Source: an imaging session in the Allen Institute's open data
# A motor cortex neuron that burst as its reward drew near

One neuron in a mouse's motor cortex was given control of a water spout. The mouse got its water on 90 of 102 trials, and the neuron's activity rose to a tall peak at the moment of reward. This looks like a cell that has learned its job.

Yet there is little sign that it learned during the session. The neuron's resting glow was bright enough to move the spout, so on most trials the water would have come anyway. Its bursts of activity did not become more frequent, and they were not timed to bring the water much sooner. Instead the neuron tended to burst when the spout had already crept close, as though it were answering the spout as well as driving it. Around it lay a sparsely active circuit with one steady partner, a few weak followers, and another cell that often took over during drinking.

## The circuit and the task

The cells lay about 150 micrometres deep in primary motor cortex, at the top of layer 2/3. Neurons in this layer combine sensory and other cortical input, excite one another, and feed the deeper neurons that send commands out of the cortex. A two-photon microscope followed 29 hand-picked cells at 58 frames per second, for 103 seconds before the task and 19 minutes during it. Their fluorescence reports calcium, which enters when a neuron fires. The records do not give the cell type, the indicator or the mouse's previous training.

A tone started each trial. Whenever the chosen cell, called the conditioned neuron, was brighter than a fixed threshold, the spout advanced at a speed proportional to the excess. If it covered 7 millimetres within 10 seconds, a lick released water. After a reward, the next trial waited until the neuron was quiet. The experimenter made the task harder three times, until the same travel needed three times the signal. The control signal usually followed the neuron by about 30 milliseconds, though brief freezes took up about a tenth of the time.

In published work on this task, mice raise the conditioned neuron's activity about 2.2-fold on average within 40 trials while most other neurons change little. Brief bursts produce most of the spout's travel in the last second before reward (Daie and colleagues, bioRxiv, 2026). That study set the threshold at the cell's median brightness before the task. Here it lay 11% below that median.

Unless stated otherwise, the numbers below come from the first 96 trials, 89 of them successful, before an optical accident ended the run. A burst means a rise of the conditioned neuron to at least 40% above its resting brightness.

## The resting neuron did most of the work

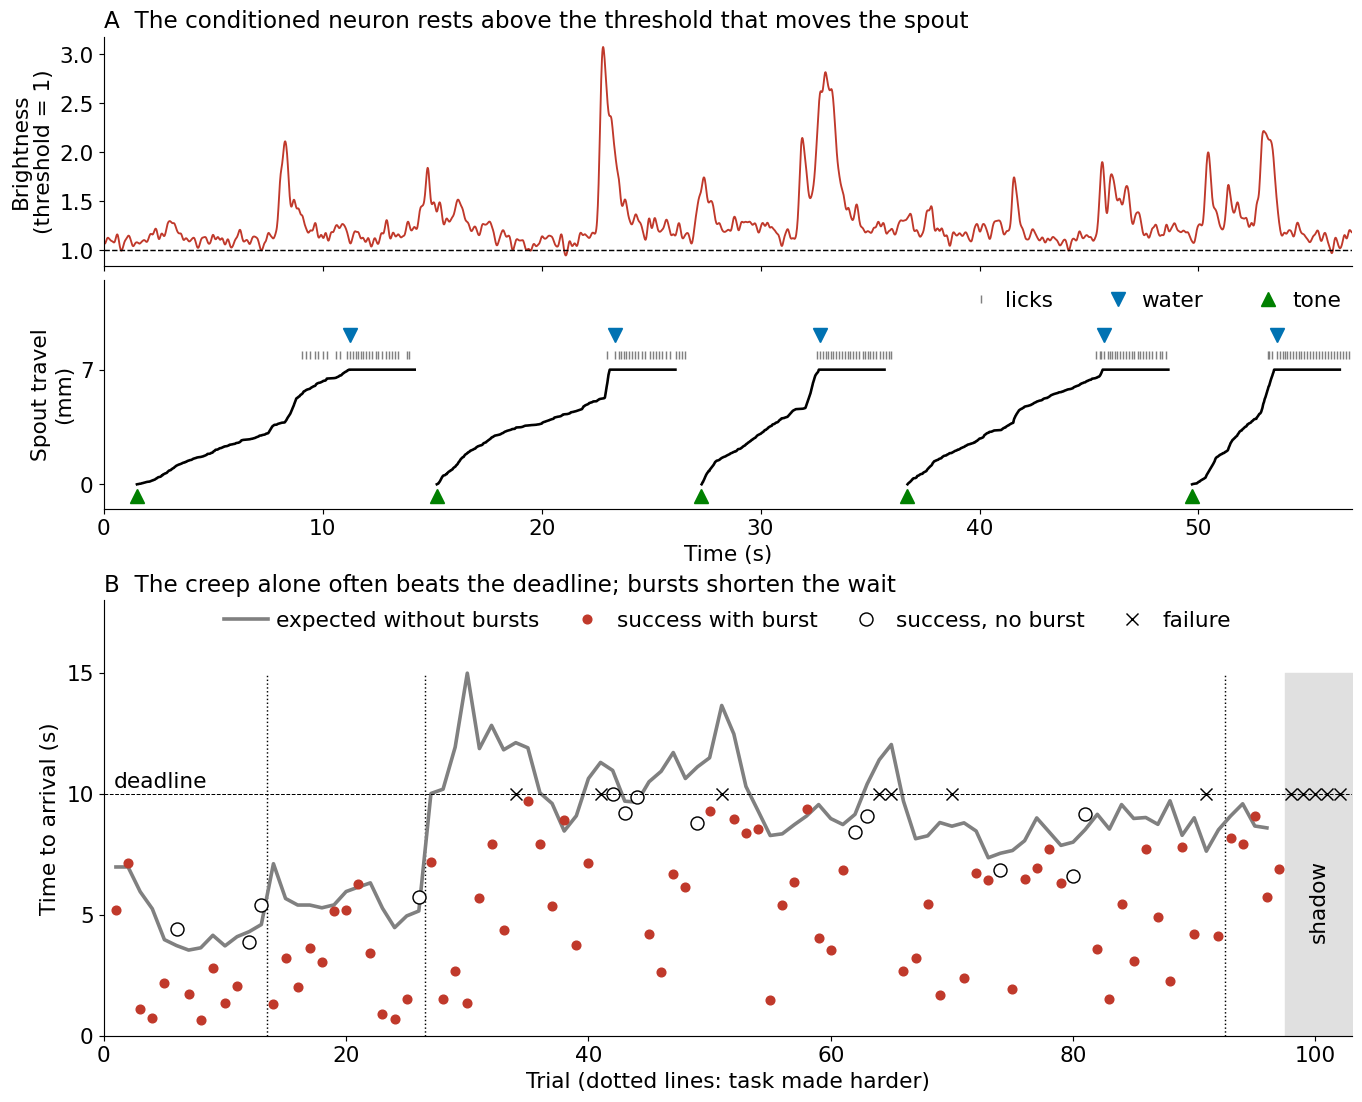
The conditioned neuron rested above its threshold. It was 9% above before the task, 17% above in the first five minutes and 25% above near the end. The spout therefore began to creep at the tone, whether the neuron burst or not. A burst added a sudden lunge to this steady approach.

On the average successful trial, the resting signal supplied 64% of the travel. It was strong enough to beat the deadline unaided on roughly 70 of 96 trials, give or take ten depending on what counts as rest. Thirteen successes actually came without any burst. Stricter or looser definitions of a burst put that count between 11 and 20.

Bursts still mattered. Trials with a burst succeeded 76 times in 77, and trials without one 13 times in 19. After the largest increase in difficulty, at trial 27, successes took a median of 5.7 seconds with a burst and 9.1 seconds without. A burst thus turned a likely reward into an almost certain and earlier one.

The mouse seemed to recover a little from that increase, with the median trial shortening from 7.1 seconds in trials 28 to 50 to 6.5 seconds in trials 74 to 96. The creep is enough to explain this. Over the same span, the time the resting signal needed fell from about 11 seconds, just beyond the deadline, to 8.6.

The rise in resting brightness was not special to this neuron. It gained 14% over the recording, and the median cell gained 12%. A slow optical change or a change across the whole tissue is thus more likely than a trained increase in steady firing. The resting signal also contains light from surrounding fibres and any spikes too sparse to resolve, so it does not imply a silent cell.

## The neuron's timing bought little

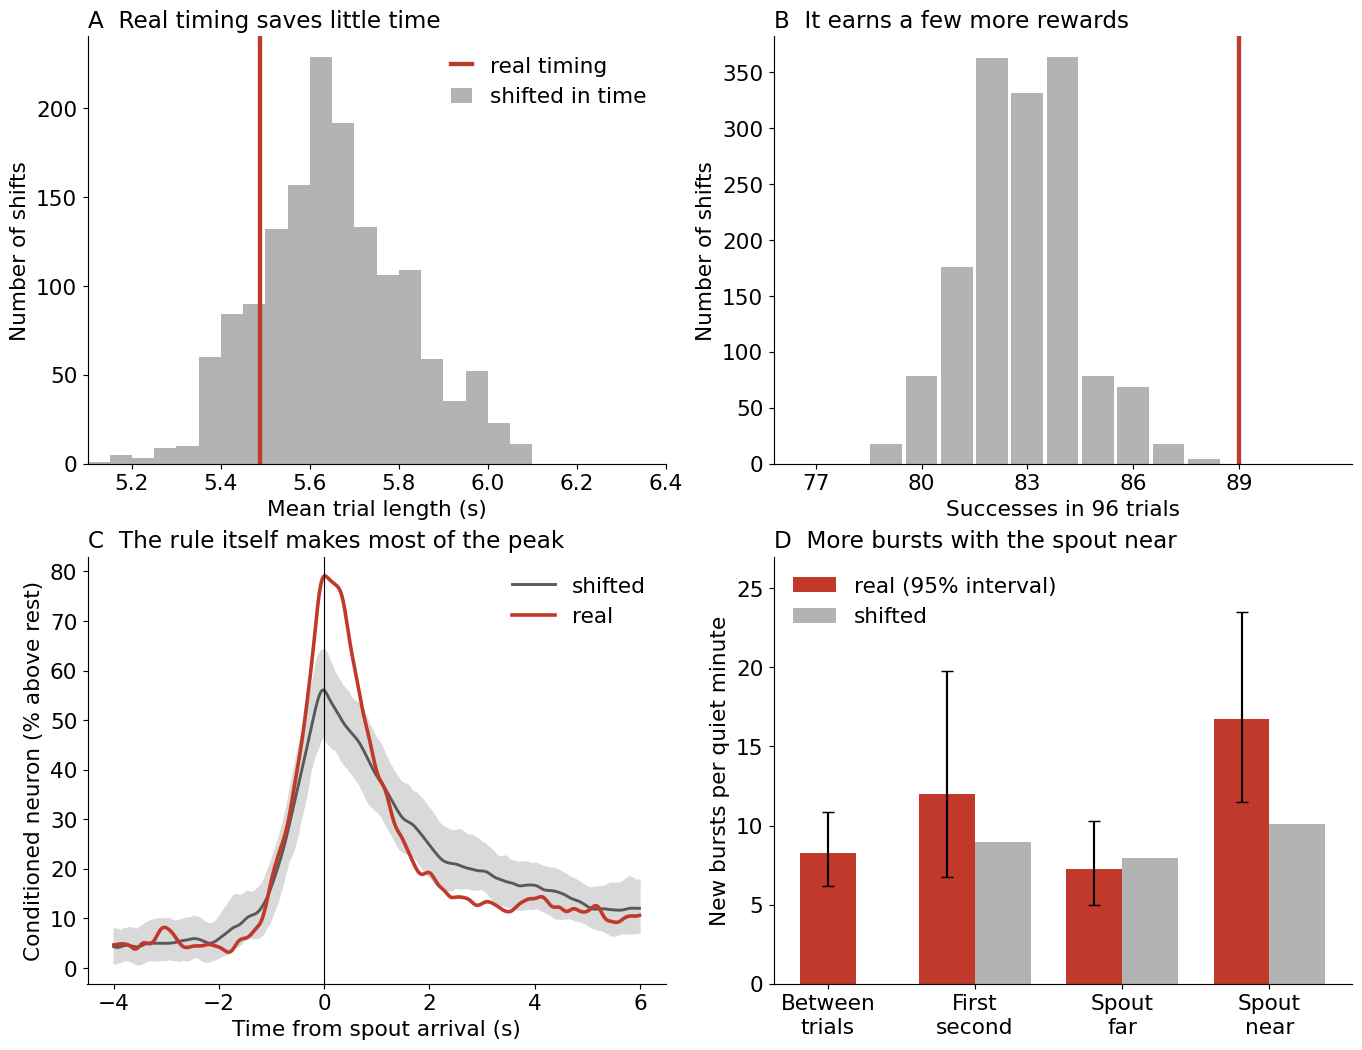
A neuron under purposeful control should fire when firing pays. One measure of that is how the same recorded activity would have fared if it had been shifted by 20 to 65 seconds against the trials. With its real timing, the mean trial lasted 5.5 seconds. With shifted timing the task rule gives 5.6 seconds, and 16% of the shifts do at least as well as the real one. Real timing did earn a few more rewards, 89 against typically 83, with most shifts giving 80 to 86. Nine successes came in the last second before the deadline, so some of that margin may be luck.

Most of the peak at reward also survives the shift. The real neuron peaked at 79% above rest, and the shifted one at 56%. The reason is that a burst pushes the spout home, so rewards gather just after bursts whenever those happen. The ramp leading up to the spout's arrival was nearly the same in both cases until its final moments.

Nor did the neuron become more active as the task went on. It burst 8.5, 5.9 and 6.2 times per minute in successive thirds of the task, and its mean activity showed no trend from minute to minute. The rate before the task was lower, 4.1 per minute, but rests on only seven bursts.

Two results point the other way. Bursts grew somewhat taller over the session (rank correlation with time 0.23), though not under every definition of a burst. And the neuron was loosely tied to the task from the start. In the first 27 trials it burst on 85% of trials, against 67% for shifted activity. Afterwards the figures were 78% and 70%, a smaller gap but not reliably so.

A plausible reason for the lack of growth is that the creep weakened the teaching signal. Reinforcement can single out a neuron only if outcomes differ according to what that neuron does, and here a trial without a burst earned the same drop two times in three, a few seconds later. Waning thirst could also have contributed. One session cannot separate the two.

## The neuron burst as the spout came within reach

The real neuron exceeded its shifted copy in one stretch, from about 0.3 seconds before the spout's arrival until 0.7 seconds afterwards. Most of that extra activity came too late to move the spout.

The start of bursts tells a similar story. Leaving aside the first second after the tone, a quiet neuron began about 7 bursts per minute while the spout was in the first 4 millimetres of its path. That is no more than the 8 per minute between trials. Once the spout was in the last 3 millimetres, the rate rose to 17 per minute. These positions are those the spout held before each burst began, so the burst did not create them. Position predicted bursts better than time since the tone did.

Shifted activity rose only from 8 to 10 bursts per minute and matched the real contrast less than 1% of the time, although the 4 millimetre boundary was chosen after the fact. The effect was weak in the first third of the session, nearly absent in the middle, and strongest in the last third, at 23 bursts per minute against 5.

This near zone is where the mouse began to act. Its tongue first touched the spout at a median of 5.7 millimetres of travel. Of 33 trial-ending bursts that began with the spout near, 17 started before the first touch and 16 after, so they straddled the onset of licking. Yet licking did not compel the neuron to fire. On successes without a burst, the mouse licked for a median of 1.4 seconds before the spout arrived. The neuron also fell back towards rest while the mouse was still drinking at about seven licks per second.

My guess is that the neuron receives input related to the approaching spout, or to the whisker, face or forelimb movements with which the mouse meets it. In the published apparatus, a pole on the spout lets the whiskers sense its approach. Such input would close a positive feedback loop: creep brings the spout near, nearness recruits the neuron, and the neuron finishes the trip. No body movements other than tongue contacts were available to tell sensation from preparation.

This response could itself be learned, since the end of the trial is just where Daie and colleagues found learned increases. Here, however, the neuron's activity in the last second before water did not grow reliably across trials (rank correlation 0.08).

## One partner shared its bursts

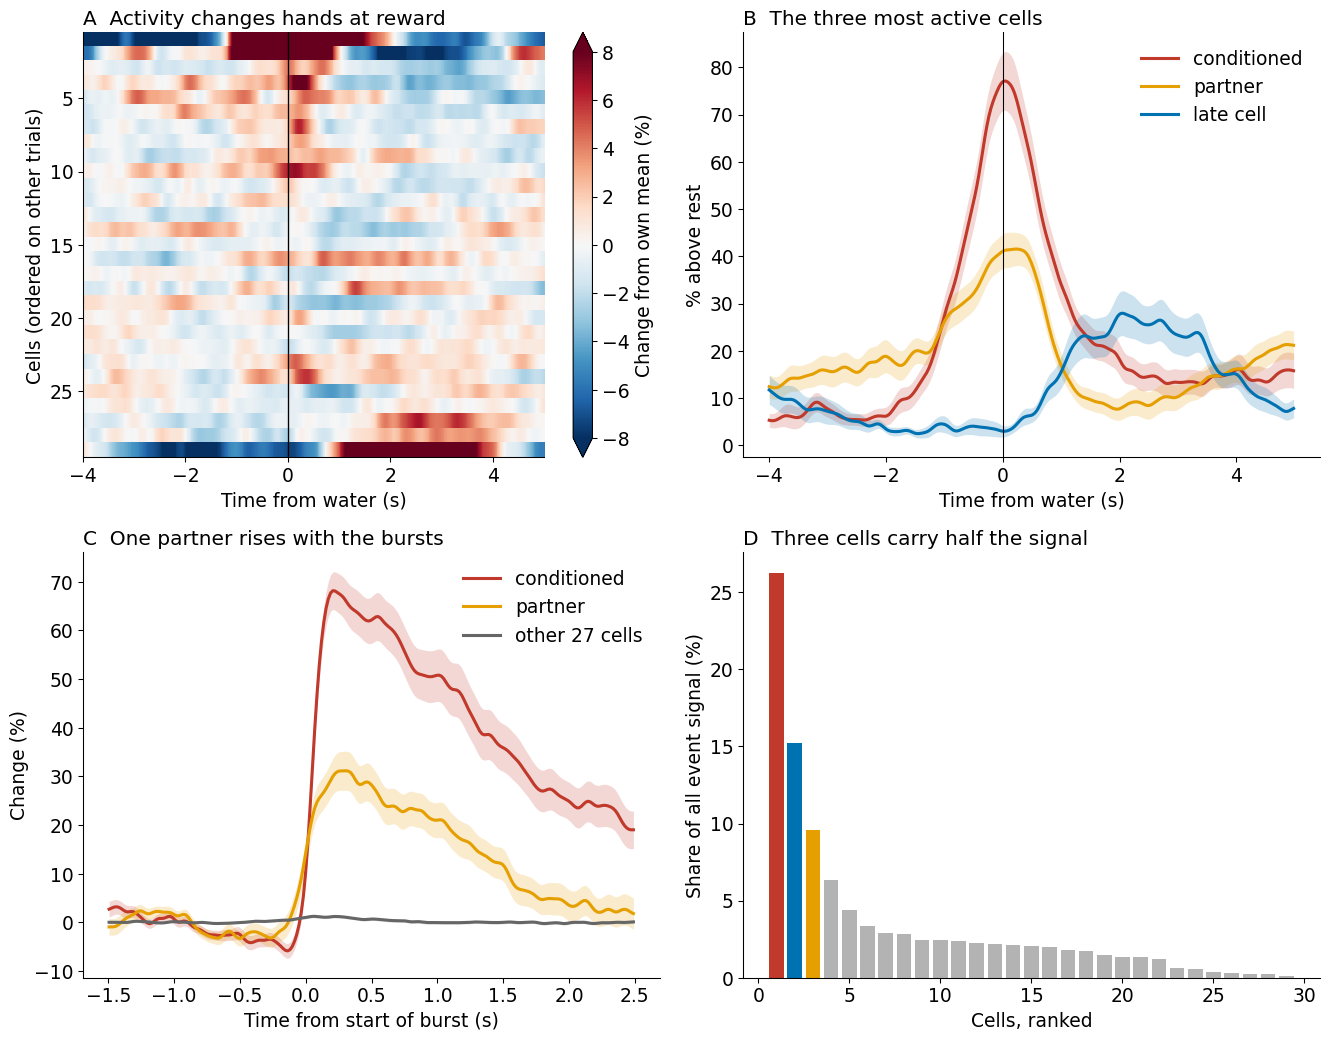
The conditioned neuron had one strong partner among the other 28 cells. Their activity correlated at 0.40, the highest of all 406 pairs, whereas the conditioned neuron's median correlation with the other cells was 0.01. The partner rose during 76% of bursts, against about 45% of random moments, and its average response peaked at about 30%. The two cells rose within about 50 milliseconds of each other, with the partner slightly ahead if anything. That lead is too small to show that one drives the other.

Training in this session did not make the pair. Their correlation was 0.49 before the task, and 0.42, 0.35 and 0.43 across its thirds. It remained 0.31 after allowing for their shared relation to tone, spout, licks and reward. They were also not one cell seen twice. About half of the partner's events came without a burst, and when a shadow later took two thirds of the conditioned neuron's light, the partner kept 98% of its own.

Six more cells rose reliably with the bursts, but only by 2 to 5%, small enough that surrounding fibres could contribute. The partner alone predicted 16% of the conditioned neuron's variance in held-out stretches of the recording. All 28 cells together predicted 18%. The bursts were therefore not a wave of arousal lifting every cell.

Seven cells besides the conditioned neuron were raised in the last second before reward. None rose clearly more than its coupling to the bursts would predict. No cell gave reliable warning 0.1 to 0.4 seconds before a burst, either. The bursts arrived abruptly, probably through an input shared by a small existing group of neurons. Daie and colleagues found that learning involves cells that are active before the trial starts, and a sample of 29 could easily miss such cells.

## Drinking quieted some cells and recruited others

Between one and three seconds after the water, eight cells fell below their own averages and three rose clearly above them. The pattern across cells repeated between odd and even trials, with a rank correlation of 0.83. Calcium events became about a fifth rarer during drinking, yet the neighbours' summed signal held level. Drinking changed which cells were active more than it changed the total.

The suppression was shallow. The partner dropped by 7% and the other seven cells by 1 to 2%. Six of the eight were also dimmer than during the early wait for the spout, so most of these dips were more than the end of a peak. Suppressed cells had about a third fewer events in held-out trials, but that fall was not significant. Local inhibition or a withdrawal of excitation could explain the dips. So could, in part, blood flow or movement: the brain shifted by just under a micrometre during drinking, and allowing for its motion shrank the dips by about a third.

One cell dominated the rise. This late cell was quiet as the spout arrived, and its average climbed to more than 25% above rest about two seconds after the water. It had 4.6 events per minute during the task and just one event in the 103 seconds beforehand. It was weakly opposed to the conditioned neuron even after allowing for trial timing (correlation −0.09).

The late cell was not a simple reporter of water or licking. It gave a large response after only 33 of 89 rewards, starting about a second after delivery. The mouse licked about 20 times whether the cell responded or not. It also gave a very large response after one of the seven failures, with no water and no tongue contact, though licks at the air would have gone unseen. It may follow a posture or movement that often comes once the mouse stops trying.

## Most cells were quiet most of the time

The median cell produced 2.2 calcium events per minute, counting rises of more than five times its noise. The rate before the task was almost the same, 2.3 per minute. A typical event peaked 42% above rest and lasted 0.6 seconds, and the median cell was active 3% of the time. Five cells had fewer than one event per minute. Across all cells there were 1,197 such rises and only six dips of equal size, so very few were noise.

The conditioned neuron was the extreme case. Its 123 bursts typically doubled its brightness, lasted 1.3 seconds and together filled 20% of the time. The intervals between them were about as irregular as those of a random process. The largest quarter carried 62% of its burst signal. Together with its partner and the late cell, it produced 51% of all the event signal in the sample.

Such unevenness is usual in layer 2/3, where inhibition is thought to keep most neurons below firing threshold while a few respond strongly. The conditioned neuron's prominence is no evidence of training, since experimenters deliberately choose active cells. Hand-picked cells probably overstate the activity of the layer, while missed single spikes understate it.

## Two striking signals came from the optics

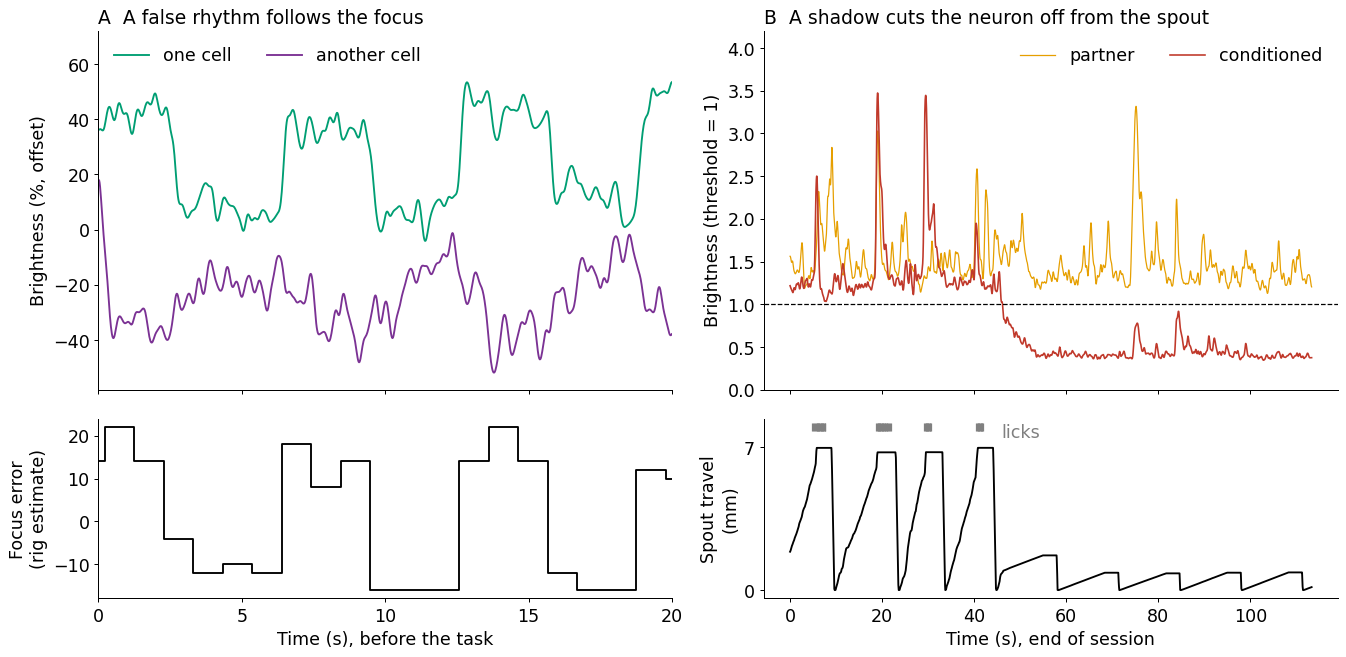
Many cells appeared to share a slow rhythm, with one group brightening as another dimmed. It could pass for two competing assemblies or for pulsing blood vessels. But the changes were abrupt steps, typically three seconds apart, and 90% of the large ones coincided with the microscope's automatic focus updates, against 18% expected by chance. Most likely the focus correction kept overshooting, moving some cells into the imaged plane and others out. Movement in depth is a known source of false activity (Ryan and colleagues, Journal of Physiology, 2020).

A typical step changed the most affected cells by 18% and the conditioned neuron by 6.5%, so it also nudged the spout's speed. With the steps included, 61 pairs of cells had correlations stronger than 0.3 in either direction. Without them, four did. The cell measurements above have this pattern removed, and the counts of rising and falling cells include only those that held both with and without the removal. Sideways image motion stayed within a few micrometres.

Then, about 18 minutes into the task, something dimmed part of the field. Two cells darkened and largely recovered, and others darkened in turn, as if an air bubble were drifting under the lens. Six cells stayed at least 15% dimmer, while the rest stayed within 7% of their former brightness. The conditioned neuron fell to 32% of its resting brightness, far below threshold.

The neuron kept firing. Two clear bursts roughly doubled its remaining light, but they could no longer drive the spout. Moved mostly by a small offset in the electronics, the spout travelled less than 2 millimetres on each of the last five completed trials, all of which failed. The sudden collapse in performance was a loss of light from a cell that was still working.

## What the session shows

In this one mouse, a success rate near 90% and a large peak at reward arose with little sign of learning within the session. The conditioned neuron fired irregular bursts, kept the partner it already had, and tended to fire as the spout came near. Its neighbours traded activity between approach and drinking with little change in their summed signal. That the free creep held learning back is a guess. It predicts that the same neuron, with a threshold held just above its resting brightness, would come to burst more often while the spout is still far away.

